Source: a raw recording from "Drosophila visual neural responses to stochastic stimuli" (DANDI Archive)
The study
The authors alter ion channel expression in single cell types of the fly's motion-detection circuit and ask how the timing of their signals affects the speed tuning of direction-selective T4 (light edges) and T5 (dark edges) cells. Tm3 is one of T4's excitatory inputs.

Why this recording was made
It is one of many from different flies and genotypes. In this living female, RNAi targets the potassium channel slowpoke in Tm3. T4 and T5 in the optic lobe carry GCaMP6f, brighter when calcium rises, imaged by two-photon microscopy (930 nm). Left: fluorescence, fixed contrast, gamma 0.9. Right: dF/F against each pixel's 25th percentile in this clip, from -45.3% (black) to +255.1% (white), dim pixels damped. Raw frames 1-780 of 12762, averaged in fours: 195 frames, 0-59.69 s, about 0.31 s each, assuming 13 Hz (a series header says 3 Hz). Smoothed by 1 px, enlarged 2x. Stored frames appear already motion-corrected, so margins or jumps may occur; bleaching is uncorrected. Visual stimuli were used, but their content and times here are not stored. Stripes or uniform flicker are probably stray stimulus light. Scale is unknown; orientation may be rotated or mirrored. No structures are labelled.

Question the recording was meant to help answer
How do T4 and T5 calcium signals behave during visual stimulation when slowpoke is targeted in Tm3?

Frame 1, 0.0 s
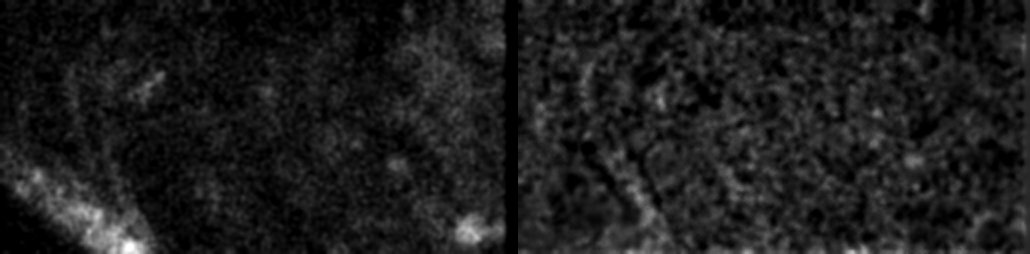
T4 and T5 are the first strongly direction-selective neurons in the fly's motion pathway. T4 dendrites in the medulla combine excitatory inputs, including Tm3 and Mi1, with differently timed and inhibitory inputs, so a light edge moving the preferred way drives them best. T5 does the same for dark edges in the lobula, using other inputs. Both send axons to the lobula plate, where four layers each represent one direction. Slowpoke is a calcium-activated potassium channel that helps repolarise cells, so knocking it down in Tm3 could reshape the timing of the light signal reaching T4. T5 gets no major Tm3 input, making it a useful comparison, though this view does not separate the two types.

At the start the labelled cells are mostly near their resting calcium. The dF/F is a fine, uncorrelated mottle, including in the close-up, with no layer or group of terminals rising together. The bright oblique band and the compact spot in the opposite lower corner hold much GCaMP6f at baseline, but they barely stand out in dF/F, so their brightness probably reflects dense labelled processes or cell bodies rather than activity. The thin light-dark streaks along the band's inner edge may be slight tissue movement. The dim, diffuse remainder is probably sparsely filled neuropil.

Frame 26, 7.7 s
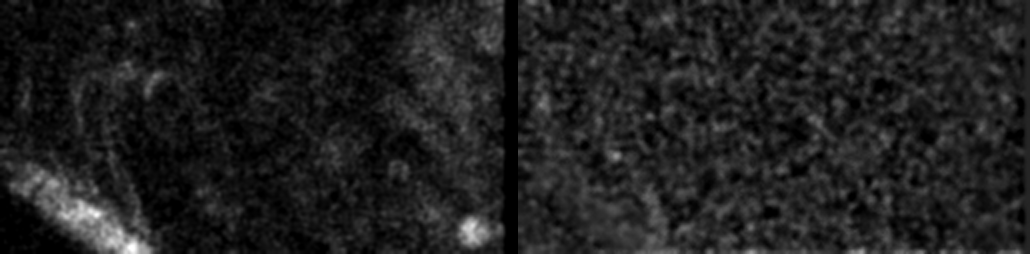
T4 and T5 stay near resting calcium through these eight seconds. The dF/F mottle keeps reshuffling without any layer or cluster of terminals brightening together, so there is no sign yet of a motion response. Either no effective stimulus is on or the response is lost in the noise, and this silence says nothing about slowpoke in Tm3.

What changes is probably the position of the brain. Thin, curved fibres running up from the dense band sharpen from about 3.7 s, and a faint spot above the compact bright one becomes a small ring, possibly a cell body with GCaMP6f excluded from its nucleus. The fibres gain no matching dF/F, while the streak along the band's inner edge fades over several seconds. A slight shift into the plane held for much of the clip explains this better than calcium entry, and strengthens the earlier movement reading. The brief bright margin at 3.7 s is a registration edge.

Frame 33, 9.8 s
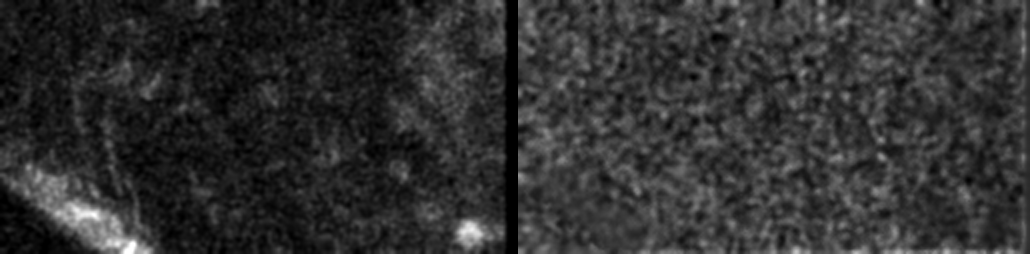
T4 and/or T5 processes in the dense band give the first response, just as the fly's visual input begins to change. GCaMP6f in the middle and lower part of the band climbs from about 7.7 s to roughly a quarter above its earlier level by 8.3-9.2 s, then falls back toward it by 10 s. Background starts to rise at about 8.0 s, everywhere by a similar amount, including the nearly unlabelled corner; stray light from a brightening display is the likeliest source. The band gains several times more than that added light, and far more than its small sideways movements could produce, so calcium entry is the best reading, although a shift in depth cannot be excluded. The dF/F view hides it, because the same stray light is a large fraction of dim tissue.

A dense layer with thin fibres leaving it could be the dendrites of T4 in the proximal medulla or of T5 in the first lobula layer [PMC6338461]. Light onset would favour T4, but that identity is a guess.

A spot at the upper margin also flashes at 9.2 s. The light ramps up gradually rather than stepping, so it could be a spreading light edge. None of this says what slowpoke loss in Tm3 does.

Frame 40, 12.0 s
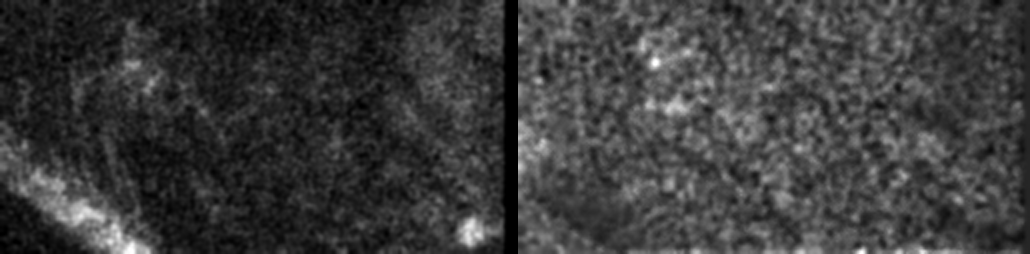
T4 and/or T5 cells now give their first travelling response: a calcium signal passes through neighbouring processes in sequence, as expected when an edge crosses the fly's visual field and drives a retinotopic map point by point. At 10.5 s a tight cluster lights up at the lower margin, with a weaker one beside it toward the compact spot. By 11.1 s activity occupies an oblique row higher up; it then concentrates farther along at 11.4 and 11.7 s, and only faint spots remain near the curved fibres by 12.0 s. Each site fades within about one or two frames, so its drive is brief.

The fibres and dense band barely move, and the dF/F patches match fluorescent clumps, so tissue shift or uniform stray light cannot explain this. The dim region I called sparsely filled neuropil therefore contains responsive arbors, probably axon terminals. Meanwhile the upper end of the dense band, which had risen little when its middle did, begins to brighten at 11.4-12.0 s, so activity may also be moving along the band. Without edge polarity, speed or a control, neither T4 nor a slowpoke effect can be singled out.

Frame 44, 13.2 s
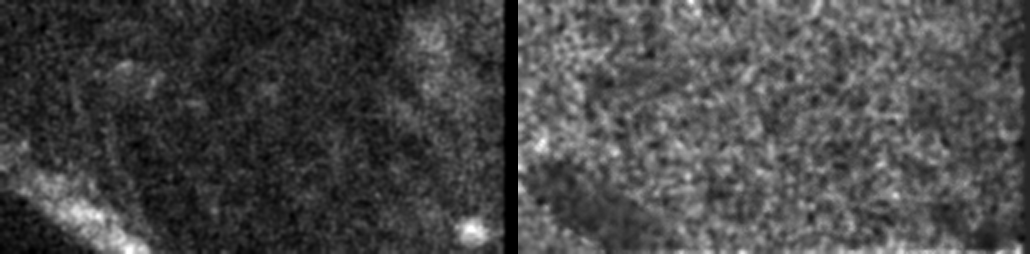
The T4 and/or T5 response continues as an orderly sweep and then leaves the imaged plane, which fits an edge still crossing the fly's visual field. Calcium rises above the curved fibres at 12.3 s in a compact cluster with matching GCaMP6f clumps, reaches the upper margin at 12.6 s while one spot lingers behind it, and remains only at that margin at 12.9 s. By 13.2 s the path is back in the noise. The faint spots at 12.0 s were therefore part of the advancing response rather than its end.

The sweep has taken about 2.4 s since 10.5 s, yet each site is active for only one to two frames. Successive cells are probably driven as the edge passes their receptive fields, then calcium is cleared. These four-frame averages and GCaMP6f's own kinetics blur any Tm3-dependent timing change.

Two denser regions join in. The spot at the side margin is the upper end of the dense band, which peaks at 12.3 s, more than half above its resting brightness, about 3 s after the band's middle; a small in-plane shift would not brighten it so much. At 13.2 s the broad labelled neuropil at the far end of the upper margin also brightens beyond the added stray light, as if the edge has moved on to the part of the map it represents.

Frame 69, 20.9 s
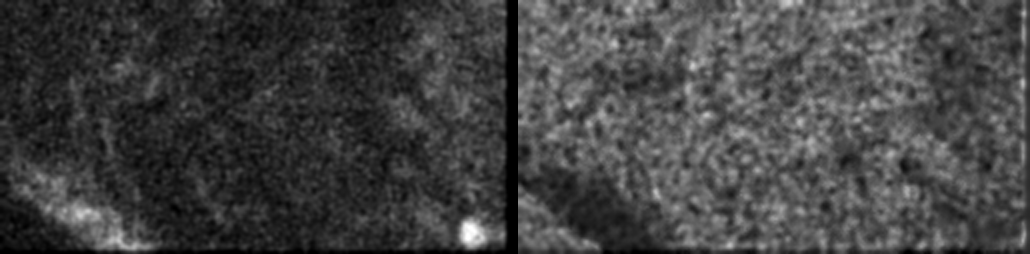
T4 and T5 settle back near resting calcium: the neuropil at the far end of the upper margin fades over about a second after 13.2 s, and no second sweep appears between 14.5 and 20.9 s. The dF/F is again unorganised mottle along the earlier path. Another 2.4 s sweep should have been noticed, though a response of one or two frames at a single site could have been missed. The display probably still looks bright to the fly: the lift levels off at about 14 s and holds until about 20 s, easing only slightly by 20.9 s, across dim tissue and in the nearly unlabelled corner beyond the dense band. Sustained light without a moving edge would give these cells little to respond to, but motion in a non-preferred direction or outside the imaged receptive fields would look the same. This quiet therefore reveals nothing about slowpoke in Tm3.

The upper end of the dense band has returned to rest by about 15 s, so its response was brief too. The rest of the band dims slowly until about 20 s while the compact spot stays bright; brief sideways movements occur near 18 and 20 s, so a slight plane shift probably contributes, though a slow fall in calcium is possible.

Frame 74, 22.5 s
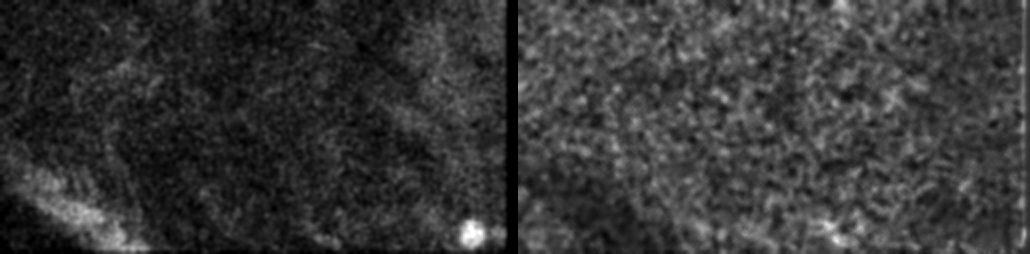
T4 and/or T5 cells begin another local response just as the fly's visual input probably darkens. The lift in dim tissue declines gradually from about 20 s and is little more than half its peak by 22.5 s, including in the nearly unlabelled corner beyond the dense band. The band itself changes little, so this looks like fading stray display light rather than a loss of calcium.

At 22.5 s a tight cluster rises in dF/F at the lower margin, close to the weaker cluster that opened the first sweep, and it matches faint GCaMP6f clumps there. Falling background light cannot produce a local rise, so calcium is probably entering these processes as a new edge reaches their receptive fields.

A gradual darkening would fit a dark edge spreading across the display, which should favour T5, a pathway without major Tm3 input. By the same logic, the gradual lift that began at 8 s may have been an advancing light edge, favouring T4. Both polarities are guesses, and one frame does not yet make a sweep.

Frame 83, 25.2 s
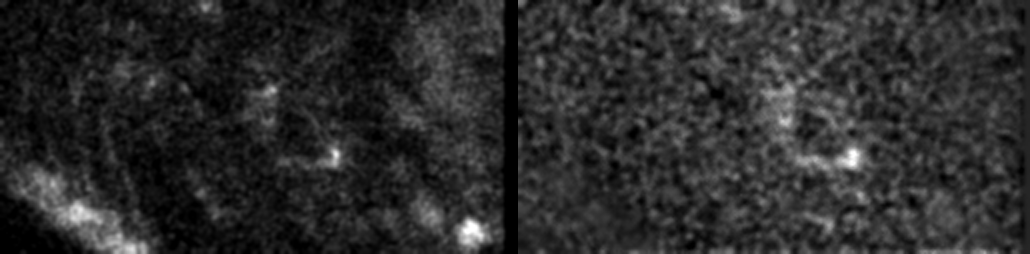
The T4 and/or T5 cells turn the local response at 22.5 s into a second, broader and less orderly spread of calcium. At 22.8 and 23.1 s processes near the lower margin are joined by an oblique row closer to the curved fibres; by 23.4 s activity reaches farther up that row and into a separate central process, and from 23.7 s a patch above that process rises too. This progression fits an edge crossing neighbouring receptive fields, though no single clean path emerges this time.

The central process and the patch behave differently from sites in the first sweep, because they hold their calcium. The process rises at 23.1-23.4 s, dips by about a quarter but never empties, and is strongest at 25.2 s, when a thin neurite ending in a bright swelling, probably a terminal, stands out. It stayed silent throughout the first sweep, so it probably prefers this stimulus. Repeated drive, or overlapping cells responding in turn, could sustain it.

A round body beside the compact spot brightens slowly from about 22.8 s while the spot itself changes little. It may be a cell body filling with calcium more slowly than the terminals, or a slight plane shift. About two-thirds of the dim-tissue lift has gone by 25.2 s, supporting a darker display. That makes T5 plausible, not established.

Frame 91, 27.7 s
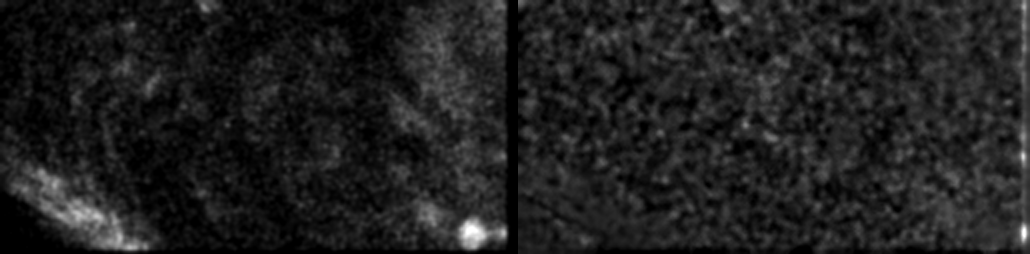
The T4 and/or T5 cells finish their second response, and calcium clears from one group of processes before another. The central terminal is still strong at 25.5 s, has mostly faded by 26.2 s and is lost in the noise by 26.5 s, so it has been active for about 3 s. The broader cluster nearer the curved fibres stays raised through 26.2 s, shrinks to a few spots at 26.5 s and is nearly gone by 26.8 s. Neighbouring cells were probably driven at different times as an edge crossed their receptive fields. A brief tissue shift near 26.5 s, marked by the bright side margin, may add to the terminal's loss but does not easily explain the staggered fading.

The round body beside the compact spot stays bright until about 27.7 s, outlasting the processes, as slow calcium clearance from a cell body would.

This response has lasted about 4 s, against 2.4 s for the first sweep. A slower edge, different direction or different cell type could explain that, so it is not evidence of a slowpoke effect. The dim background levels off at its low value by about 27.5 s, so the display has probably finished darkening.

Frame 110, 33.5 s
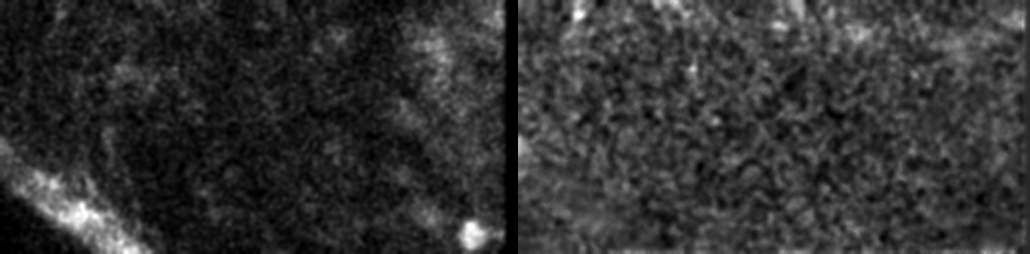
T4 and T5 stay near resting calcium from 28.6 to 31.7 s, with no cluster or sweep along the earlier paths, so the second response did not rebound. The dim-tissue background is low and steady here, as expected if the display has settled at its darker level.

The display then brightens again, and labelled cells respond at once. Background lifts from about 32.0 s, 24 s after the first lift. The middle of the dense band brightens with it, about 40% above rest by 32.9 s, far more than the added light. As at 8 s, calcium entry tied to light onset is the likeliest cause; the band shifts by only a small amount, which cannot brighten it this much in the plane.

From 32.9 s a compact cluster rises just inside the upper margin, with matching GCaMP6f. The broad neuropil at the far end of that margin joins by 33.2 s, and further spots appear along the margin at 33.5 s. That neuropil was the last region to respond at the end of the first sweep and is now among the first, so T4 and/or T5 processes are probably starting a response to an edge arriving from another direction. Some margin spots could be new material entering the plane, so an orderly spread inward would strengthen the calcium reading.

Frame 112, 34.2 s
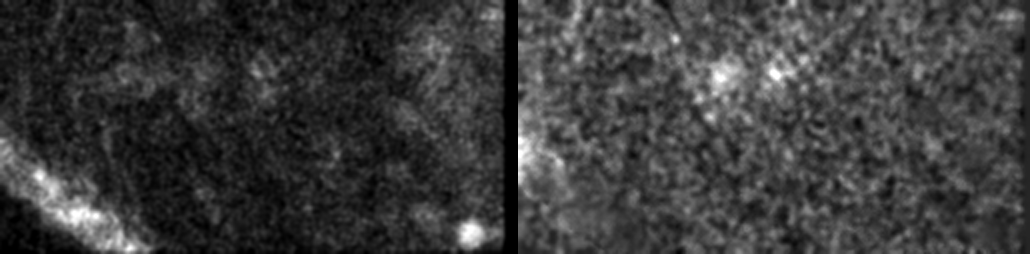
The T4 and/or T5 cells are producing a third response, and it moves inward from the upper margin, opposite to the first sweep. At 33.8 s calcium peaks in a curved cluster at that margin, with a weaker patch nearby, while the neuropil at the far end of the margin is still raised. By 34.2 s the cluster has faded and two groups deeper in the tissue have risen, matching GCaMP6f clumps. This orderly spread favours calcium over new material entering the plane, the alternative I left open. An edge crossing the receptive fields in reverse probably drives them; whether the same cells answer both directions, or differently tuned neighbours do, is unresolved.

Dim tissue keeps brightening, so this is probably a light edge, which would favour T4 and make Tm3 input relevant. Without a control, slowpoke's effect still cannot be judged.

The upper end of the dense band roughly doubles in brightness at 33.8-34.2 s, following the band's middle as it did in the first sweep, but by a shorter interval. It did not respond during the darkening, so it too seems driven by light edges. The small tissue shift seen here could account for only a little of this rise, though it may explain the thin upper-margin streak.

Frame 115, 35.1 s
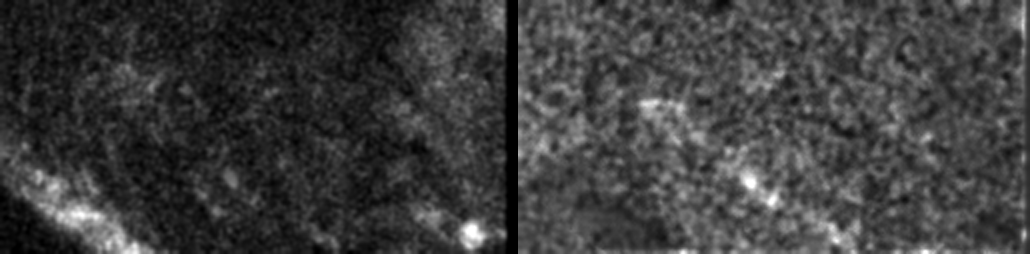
The T4 and/or T5 cells carry the third response from near the upper margin down to the lower margin, probably as an edge crosses their receptive fields in the reverse order. Calcium peaks in a compact spot at 34.5 s, in a broader cluster farther down at 34.8 s, and in spots and a fainter row reaching the lower margin by 35.1 s. Most sites brighten and fade within one or two frames, with matching GCaMP6f clumps at the strongest.

Not every process follows this path. Two small spots stay active from 34.5 to 34.8 s before fading, and a thin neurite ending in a swelling stands out at 34.8 s, with nearby activity persisting. These may be differently tuned or repeatedly driven cells. The central terminal that held its calcium during the second response stays silent.

The two sweeps overlap in the tissue, but neighbouring direction layers could blur together, so this does not show weak direction selectivity. The upper end of the dense band holds its peak through 34.5 s and fades by about 35.4 s, in step with the sweep, as a brief calcium response would.

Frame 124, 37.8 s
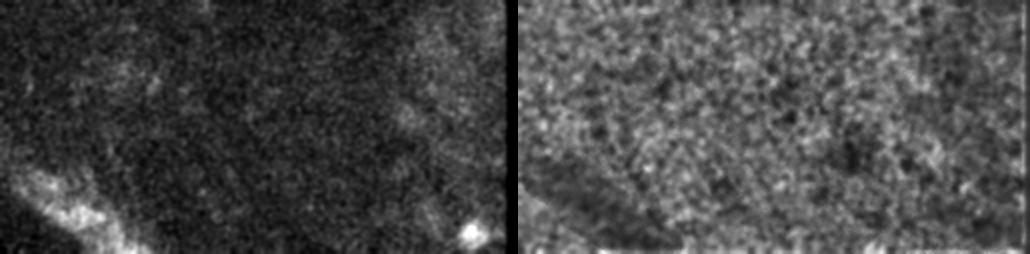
The T4 and/or T5 cells finish the third response as it leaves through the lower margin, where the first sweep entered. The bright row at 35.1 s has gone quiet by 35.7 s, when only a small cluster at that margin remains raised, and by 36.0 s the path is back in the noise. From its first cluster at 32.9 s the response lasted about 2.8 s, close to the first sweep's 2.4 s. This fits an edge crossing the same part of the map at a similar speed in the opposite direction, although the plane has shifted slightly between the two.

The middle of the dense band is slower to recover: it stays above rest through 37.5 s, while its upper end is quiet by 36 s.

Background keeps climbing until about 38 s, including in the nearly unlabelled corner. The display is therefore probably still brightening after the sparse processes fall silent, as if a light edge has moved on to parts of the visual field not represented here. That strengthens the T4 reading, but does not reveal what slowpoke loss in Tm3 does.

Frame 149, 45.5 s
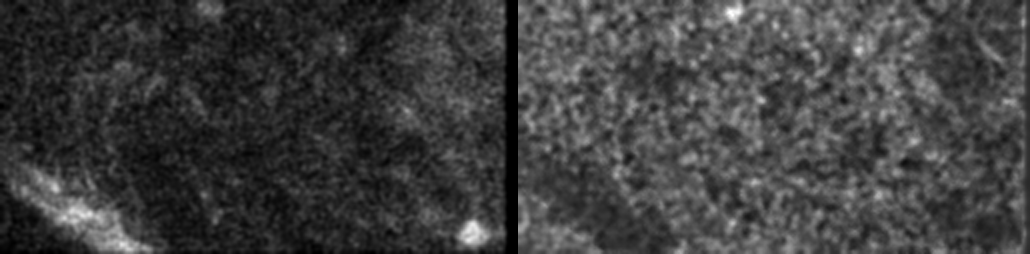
T4 and T5 stay near resting calcium through 44.3 s while the display probably remains bright: dim tissue keeps its raised background, and no cluster or sweep interrupts the mottle. Sustained light without an edge crossing their receptive fields would leave them quiet, as after the first sweep.

At 45.5 s, a compact spot rises at the upper margin, matching a GCaMP6f clump there, while the surrounding background falls. A local rise against fading stray light probably means calcium is entering T4 and/or T5 processes as a dark edge arrives, which would favour T5. The spot appears about 12 s after the third response began at this margin, the same interval that separated the first two responses at the lower margin. The stimulus may therefore pair a light and a dark edge moving the same way, then reverse direction.

One frame is not yet a sweep, and a thin streak near the side margin suggests slight tissue movement, which could contribute to the spot.

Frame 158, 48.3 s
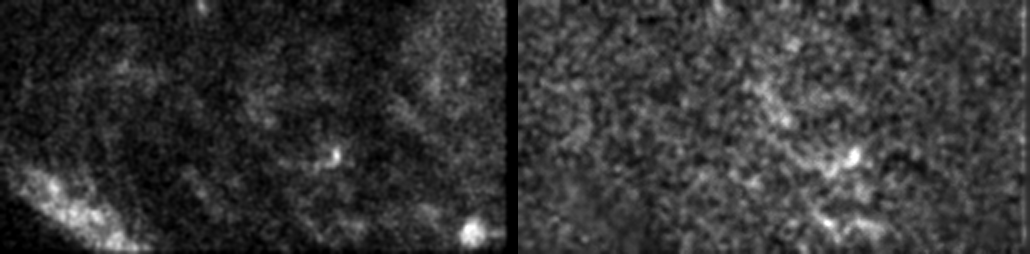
The T4 and/or T5 cells turn the 45.5 s spot into a fourth response, which sweeps inward from the upper margin like the third. Calcium rises just inside that margin at 45.8-46.2 s, deeper at 46.5-46.8 s, in scattered spots farther down by 47.4 s and near the lower margin by 48.0 s. Background falls meanwhile, so this is probably a dark edge moving the same way as the light edge before it. That supports the proposed pairing and favours T5.

The response does not simply leave. The central terminal from the second response switches on again at 47.1-47.4 s, 24 s after its first activation, and at 48.3 s its neurite and swelling stand out with matching GCaMP6f. It responded to neither light sweep in between, so it appears to be driven by dark edges, as a T5 terminal would be. The lower-margin processes stay active, and a patch on the path already crossed keeps much of its signal. Differently tuned cells or repeated drive could explain this; with T5 the likelier source, it is no sign of slowpoke loss in Tm3.

The middle of the dense band also rises by about a fifth at 46.8-47.7 s, less than at light onset, while its upper end stays quiet. Some tissue shift occurs here, but the band may hold cells of both kinds.

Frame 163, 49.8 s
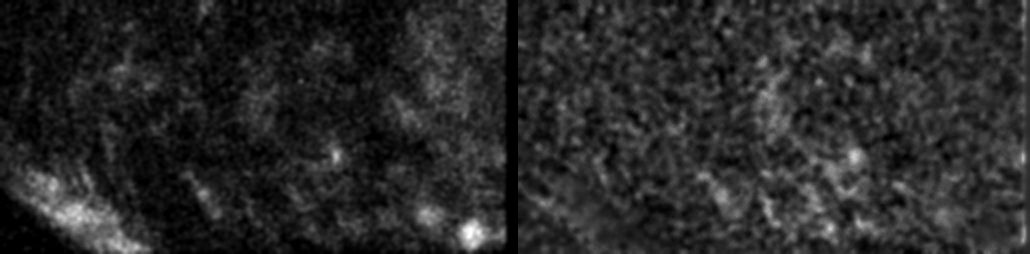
The T4 and/or T5 cells are letting the fourth response fade slowly rather than sweeping it out of the plane. The terminal stays strong through 48.9 s, then weakens but remains raised at 49.8 s. Its neighbouring neurite fades with it, the lower-margin row breaks into scattered spots, and a weak patch persists on the path already crossed. Calcium may clear slowly here, or repeated drive may sustain it.

The response has now lasted over 4 s, as long as the second, whereas the first and third took about 2.4 and 2.8 s. The fourth runs the same way as the third, so direction alone is a poor explanation for the longer responses. Both accompany falling background, which is still dropping, so probable dark-edge motion, its speed or T5 recruitment fits better; none isolates slowpoke's effect in Tm3.

The round body beside the compact spot brightens from about 48.6 s and peaks near 49.8 s, as it did late in the second response, while the compact spot is steady from 49 s. A delayed rise that recurs with each dark response fits slow calcium entry into a cell body, though a plane shift that recurs with the stimulus is possible. A short process near the dense band gains both GCaMP6f signal and dF/F.

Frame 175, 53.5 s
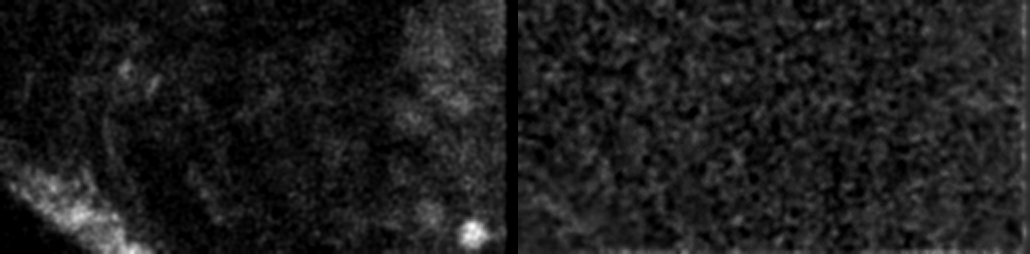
The T4 and/or T5 cells finish the fourth response, and the terminal is the last of the bright processes to clear. The lower-margin processes have mostly gone quiet by 50.5 s, while the terminal and its adjoining neurite stay raised through 51.1 s, leave only a trace at 51.7 s and are in the noise by 52.3 s. The swelling fades in place, so calcium clearance explains this better than a plane shift alone.

This response has therefore lasted about 6 s, longer than the second. The terminal alone held its signal for about 4 s, from 47.1 to 51.1 s, against about 3 s in the second response, which is longer than GCaMP6f decay usually takes, so repeated or prolonged drive is probable. With background still falling to a low level by about 52.5 s, a dark edge and T5 remain plausible, and slowpoke's effect in Tm3 stays unresolved.

The round body dims by about 52.3 s, after the terminal. The short process near the dense band fades separately by 52.9 s, probably through slight tissue movement.

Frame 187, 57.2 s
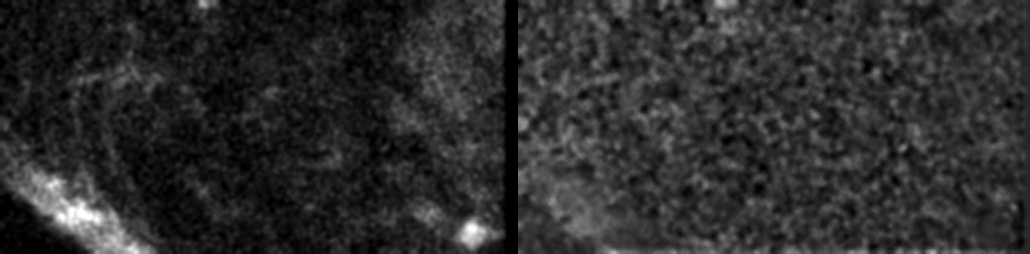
T4 and T5 stay near resting calcium until about 55.4 s, after which cells respond as the display brightens again. Background begins lifting at about 55.8 s and is clearly higher by 57.2 s. The earlier lifts began at about 8 and 32 s, so the light-dark cycle repeats every 24 s.

The dense band responds at the same moment, as in both earlier lifts: its middle climbs from 55.7 s to about 50% above rest by 56.9 s, the largest rise so far. The band keeps its form while brightening and the rise far exceeds the added light, so calcium entry at light onset is the likeliest cause. Sharper, branching fibres beside it suggest that a small plane shift contributes. Recurrence at each light onset makes chance movement an unlikely explanation, although movement triggered by the stimulus is possible.

At 56.6 s a compact spot at the upper margin brightens sharply, with matching GCaMP6f, and it is weaker by 57.2 s. The same place flashed at 9.2 s, ahead of the first sweep. No sweep has appeared yet, so it may be a separate cell responding early to the brightening. If the first cycle is repeating, the next activity should appear at the lower margin. Slowpoke's effect remains untested.

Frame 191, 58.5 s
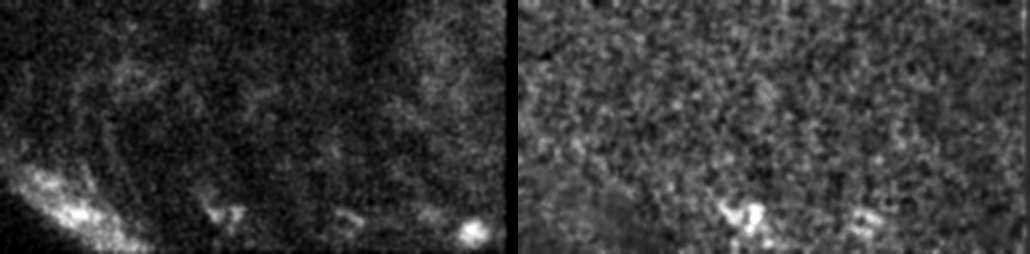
Some T4 and/or T5 cells now respond at the lower margin, where the first sweep entered. After no organised activity along the path through 58.2 s, calcium rises abruptly at 58.5 s in a tight, branched cluster, with a weaker one nearer the compact spot. Both match new GCaMP6f clumps, and the pair closely resembles the 10.5 s pattern, 48 s earlier. An edge has probably returned to the same receptive fields from the same direction; the raised background favours a light edge and T4. Direction therefore probably reverses from one light-dark cycle to the next.

The upper-margin spot brightens again at 57.5 s and is fading by 58.2 s without spreading inward, so it did not begin this sweep. It preceded the sweep in the first cycle too, which suggests a separate cell with an earlier receptive field.

The dense band's middle falls from its peak but is still about 30% above rest at 58.5 s; it stands out less in dF/F because stray light keeps rising in the dim tissue around it. Its response is therefore longer than the one or two frames of the sparse processes. The repeat suggests a reliable map, but one frame is not a sweep, and slowpoke's effect remains untested.

